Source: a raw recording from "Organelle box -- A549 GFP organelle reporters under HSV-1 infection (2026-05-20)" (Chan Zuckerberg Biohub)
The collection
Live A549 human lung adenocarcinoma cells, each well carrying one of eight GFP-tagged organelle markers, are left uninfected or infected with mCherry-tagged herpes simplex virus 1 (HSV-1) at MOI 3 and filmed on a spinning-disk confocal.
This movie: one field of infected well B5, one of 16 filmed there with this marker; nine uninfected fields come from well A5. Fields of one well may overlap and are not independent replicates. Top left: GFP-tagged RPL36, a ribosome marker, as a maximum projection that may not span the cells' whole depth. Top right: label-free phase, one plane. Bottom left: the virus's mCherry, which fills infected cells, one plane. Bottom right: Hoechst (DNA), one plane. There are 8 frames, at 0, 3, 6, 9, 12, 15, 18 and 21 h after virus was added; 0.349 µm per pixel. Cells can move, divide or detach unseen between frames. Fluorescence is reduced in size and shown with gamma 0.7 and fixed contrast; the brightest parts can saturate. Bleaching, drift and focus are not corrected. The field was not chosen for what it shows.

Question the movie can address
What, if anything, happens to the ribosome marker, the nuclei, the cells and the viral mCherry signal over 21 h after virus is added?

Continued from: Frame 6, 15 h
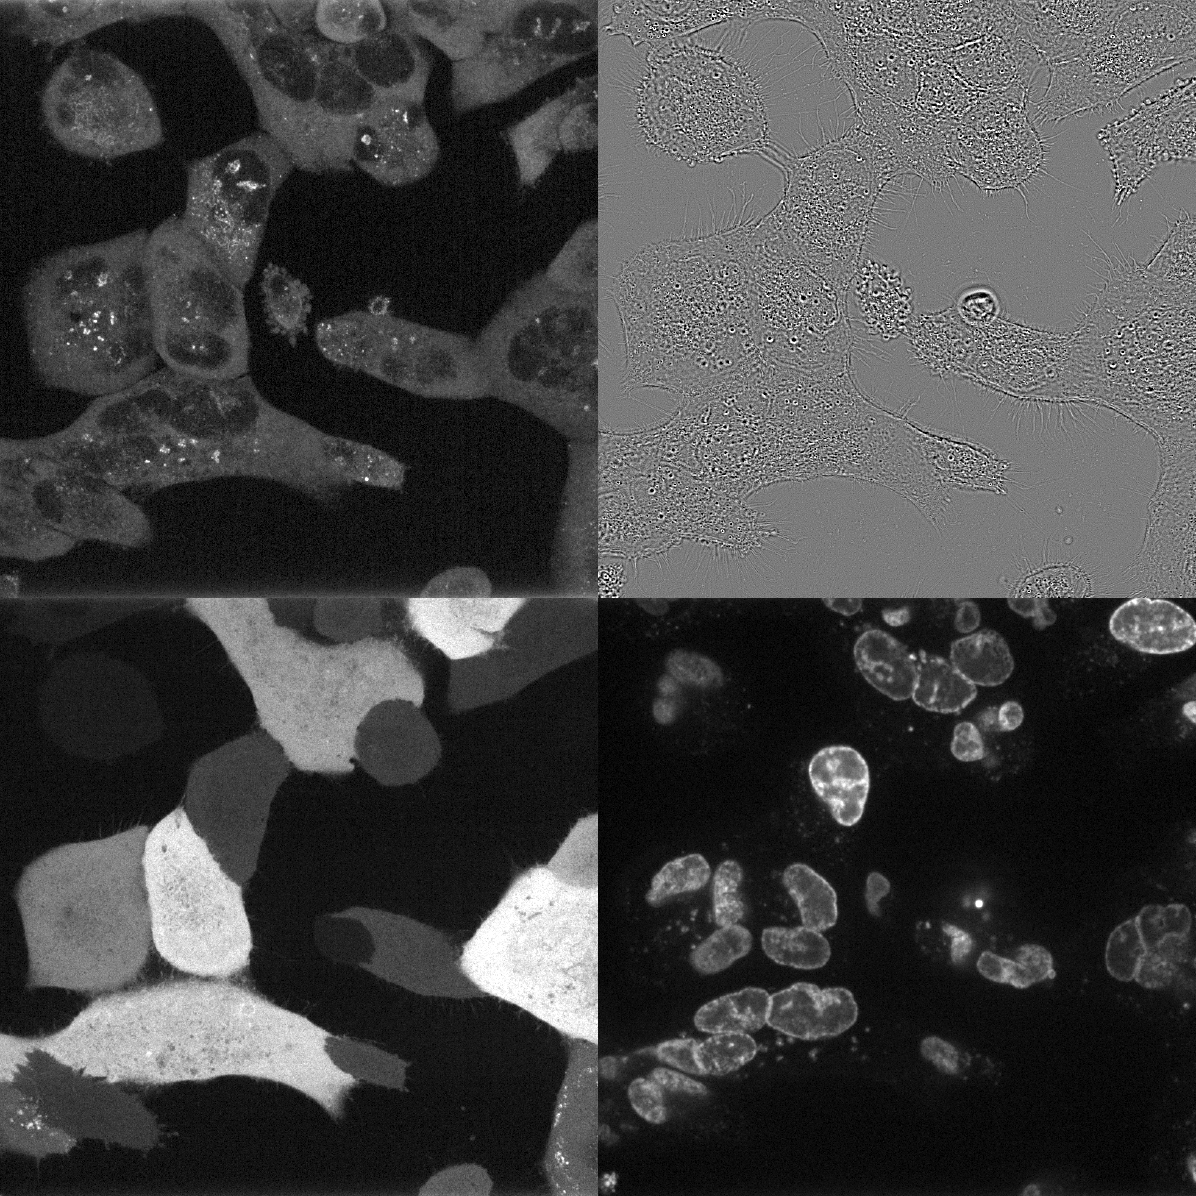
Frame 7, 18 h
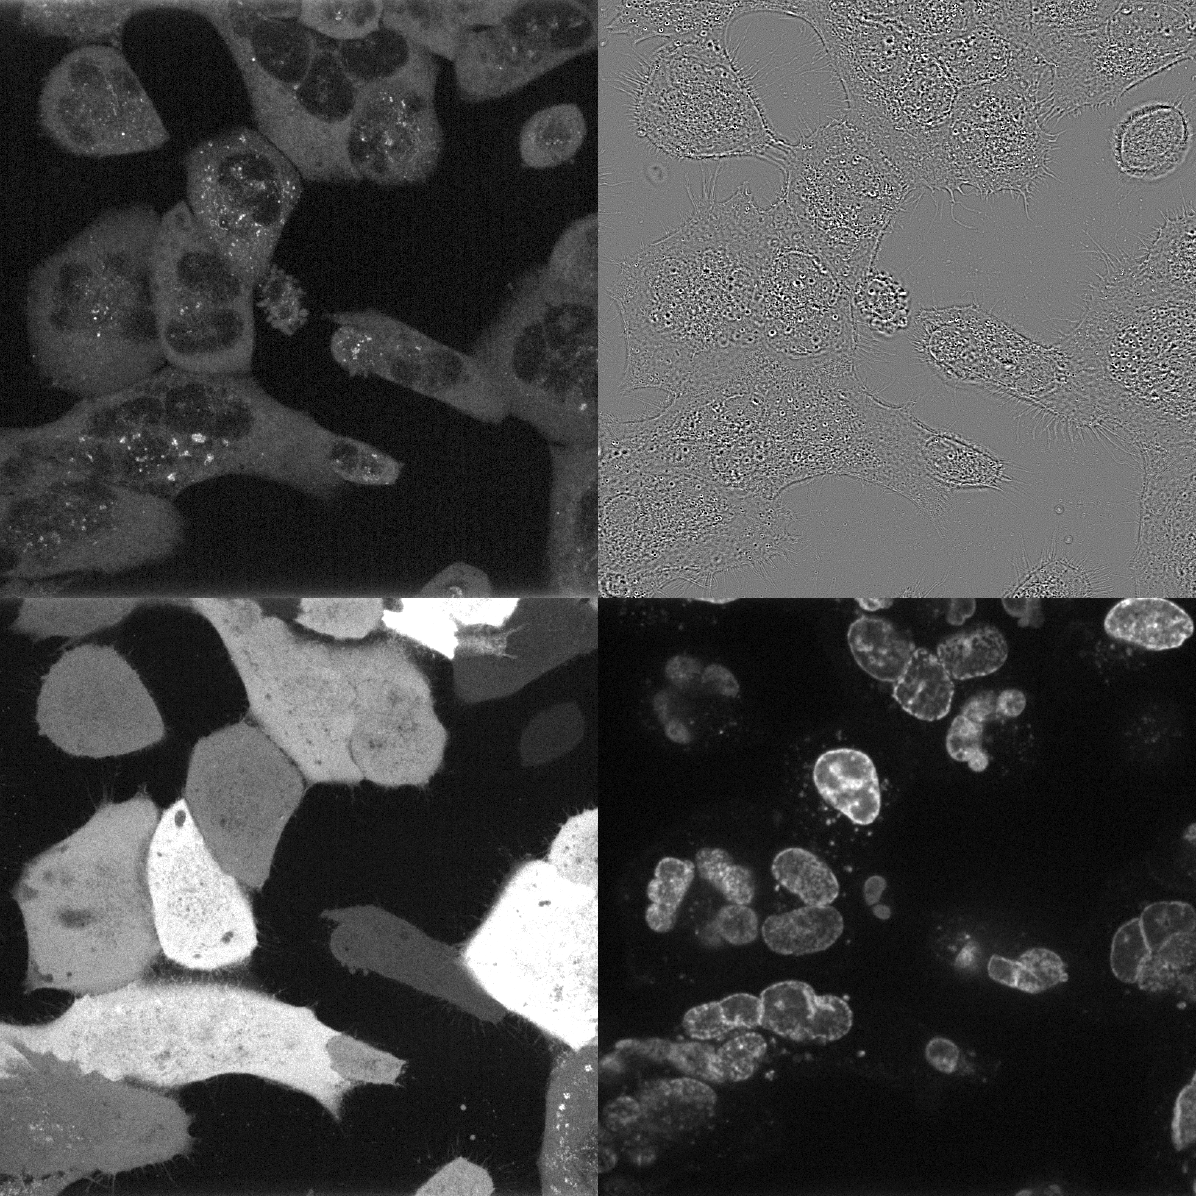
The second wave is now in strong HSV-1 expression, while several first-wave cells rise only slowly and the brightest has reached the recording limit. The upper-left rounded cell rises from barely detectable mCherry to a clear fill, and the cell above the bright binucleate one and the small cell beside the upper syncytium also brighten markedly. The syncytium itself changes little, so the small cell nearly matches it, yet a thin border still separates them.

Ribosome assembly is probably failing in these late cells too. The cell above the binucleate one loses its large GFP-RPL36 nucleolar clumps, leaving a dark nucleus with a strand and scattered puncta; Hoechst cavities persist. In several cells of the first wave, chromatin now looks finely speckled. Cytoplasmic GFP remains.

The dim spindle cell has hardly brightened, and its darker neighbour now matches it. Fusion could explain the even fill, but the neighbour keeps a rounded, blebbing outline and a shrunken, blurred nucleus, so it may be a dying cell whose own expression caught up. The upper-left cell's even fill around several Hoechst lobes favours fusion over overlap.

A right-hand cell has rounded and become dimly positive. The rounded apoptotic remnant is gone. The blebbing mCherry-negative body persists with two smooth Hoechst bodies, without the condensed look of the earlier apoptotic cell, so its fate is open.

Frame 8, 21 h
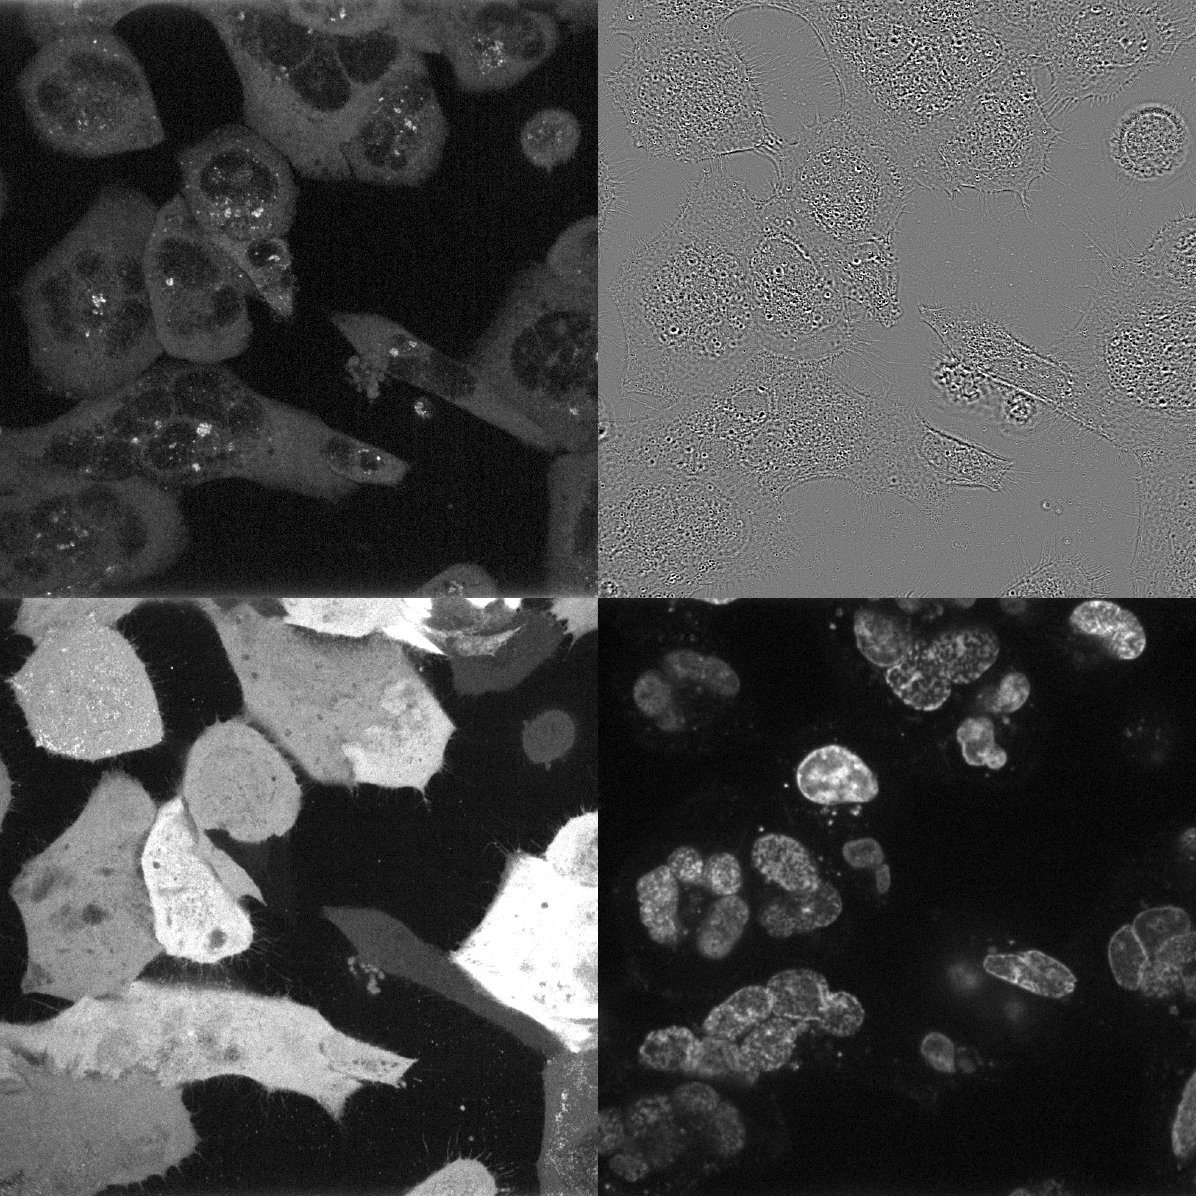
HSV-1 expression is still climbing in the late cells while the earliest stop brightening. The upper-left cell and the one above the binucleate cell gain much more mCherry; the upper-left cell also gains surface or cytoplasmic puncta of unknown nature. The small cell beside the upper syncytium now outshines it across a jagged border, so they probably remain unfused. The dim cell at the elongated syncytium's tip nearly matches its host, by fusion or catching up.

Hoechst speckling is now clear in the binucleate cell and the multinucleate cell beside it as well as in both syncytia, probably late chromatin reorganisation, and the elongated syncytium's nuclei pack together. Most nuclei there lack compact GFP-RPL36 nucleoli, yet cytoplasmic GFP persists: ribosome assembly probably fails before the existing pool is lost.

Where the blebbing body lay, a small, spread, almost mCherry-negative cell with two Hoechst bodies and a bright nucleolar GFP spot appears. It is probably the same cell, which then had contracted and blebbed without dying, though a 3 h interval cannot exclude another cell moving in. Beside the spindle cell, now thinner and still dim, lies blebbed debris with similar mCherry and a blurred Hoechst body. This is probably its former neighbour, dying as a separate cell.

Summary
Ribosome production needs an organised nucleus: in these A549 cells GFP-RPL36 joins pre-60S particles in nucleoli, then fills the cytoplasm as finished subunits. HSV-1 probably breaks this route at its nuclear end. From 0 to 3 h, nucleoli were compact and the sheet nearly confluent. At 6 h, the first cells showed faint mCherry and the sheet was loosening. By 9–12 h, viral expression rose strongly but out of step between cells. Hoechst moved to rims and strands, as when replication compartments push chromatin outward in other work (PMC6832731), and nucleolar GFP became faint or granular in many nuclei. From 15 to 21 h, a second group of cells switched on and went through similar changes, while early cells neared a plateau or detector saturation; late nuclei became speckled and crowded within multinucleate cells. Typical nucleolar contrast fell by about three quarters over 21 h, against 16–33% in two uninfected fields. Cytoplasmic GFP-RPL36 persisted but dimmed by about a third (uninfected: −18% to +4%), consistent with long-lived ribosomes outlasting their assembly sites. In other work HSV-1 separates ribosome assembly factors from pre-rRNA and lowers ribosome supply (PMC12204162). Gaps grew from 1% of the field to about 40% by 12 h, then stopped growing.

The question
This movie answers it partly. It clearly shows asynchronous mCherry rise (6–21 h), from about a quarter of the field at 9 h to three quarters at 21 h, chromatin rearrangement (9–21 h) and wide gaps (9–21 h). Compact nucleolar GFP-RPL36 is lost from most strongly positive cells by 21 h. At 12 h mCherry-negative nuclei are no clear control: some keep bright nucleoli, others are already weak. The cell above the bright binucleate one does change as its mCherry rises (12–21 h). In the two uninfected fields examined, gaps close and nucleoli stay compact, and two other infected fields repeat the retraction and nucleolar loss, so these changes belong to the infected well and probably to HSV-1. Each condition is one well, so a well effect cannot be excluded. Hoechst dims in uninfected fields too, so its dimming is not DNA loss. Fusion is likely but not proven at 3 h intervals. Ribosome synthesis was not measured, and cytoplasmic dimming may reflect changed cell thickness as well as ribosome loss.

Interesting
1. Neighbours keep sharp mCherry steps, even when both express strongly (15–21 h), while other cells hold many nuclei in one even fill. Fusion may need a particular viral or junctional state. Confidence: high for the borders, moderate for fusion. Test: mix cells with different cytoplasmic dyes, image every few minutes and block viral gB.

2. The spindle-shaped cell stays dim from 15 to 21 h beside a near-saturated syncytium, while other late cells brighten. It was already positive at 9 h, so it may restrict HSV-1 after expression starts; dilution by fusion is less likely, because its dying neighbour seems to have stayed separate. Confidence: moderate for the plateau, low for the cause. Test: track it densely, staining for ICP4, ICP8 and interferon-response proteins.

3. Retraction begins at 6 h, when mCherry is barely detectable, and some mCherry-negative nuclei have weak nucleoli by 12 h. Early viral genes may act before enough reporter accumulates, or signals or inoculum may affect bystanders. Confidence: high for retraction, moderate for nucleoli. Test: add mock and UV-inactivated inoculum wells, and stain for ICP4, nucleolin and new rRNA. Late bright GFP granules are weaker evidence: about half or more coincide with Hoechst-channel puncta, so many are probably lysosomal.

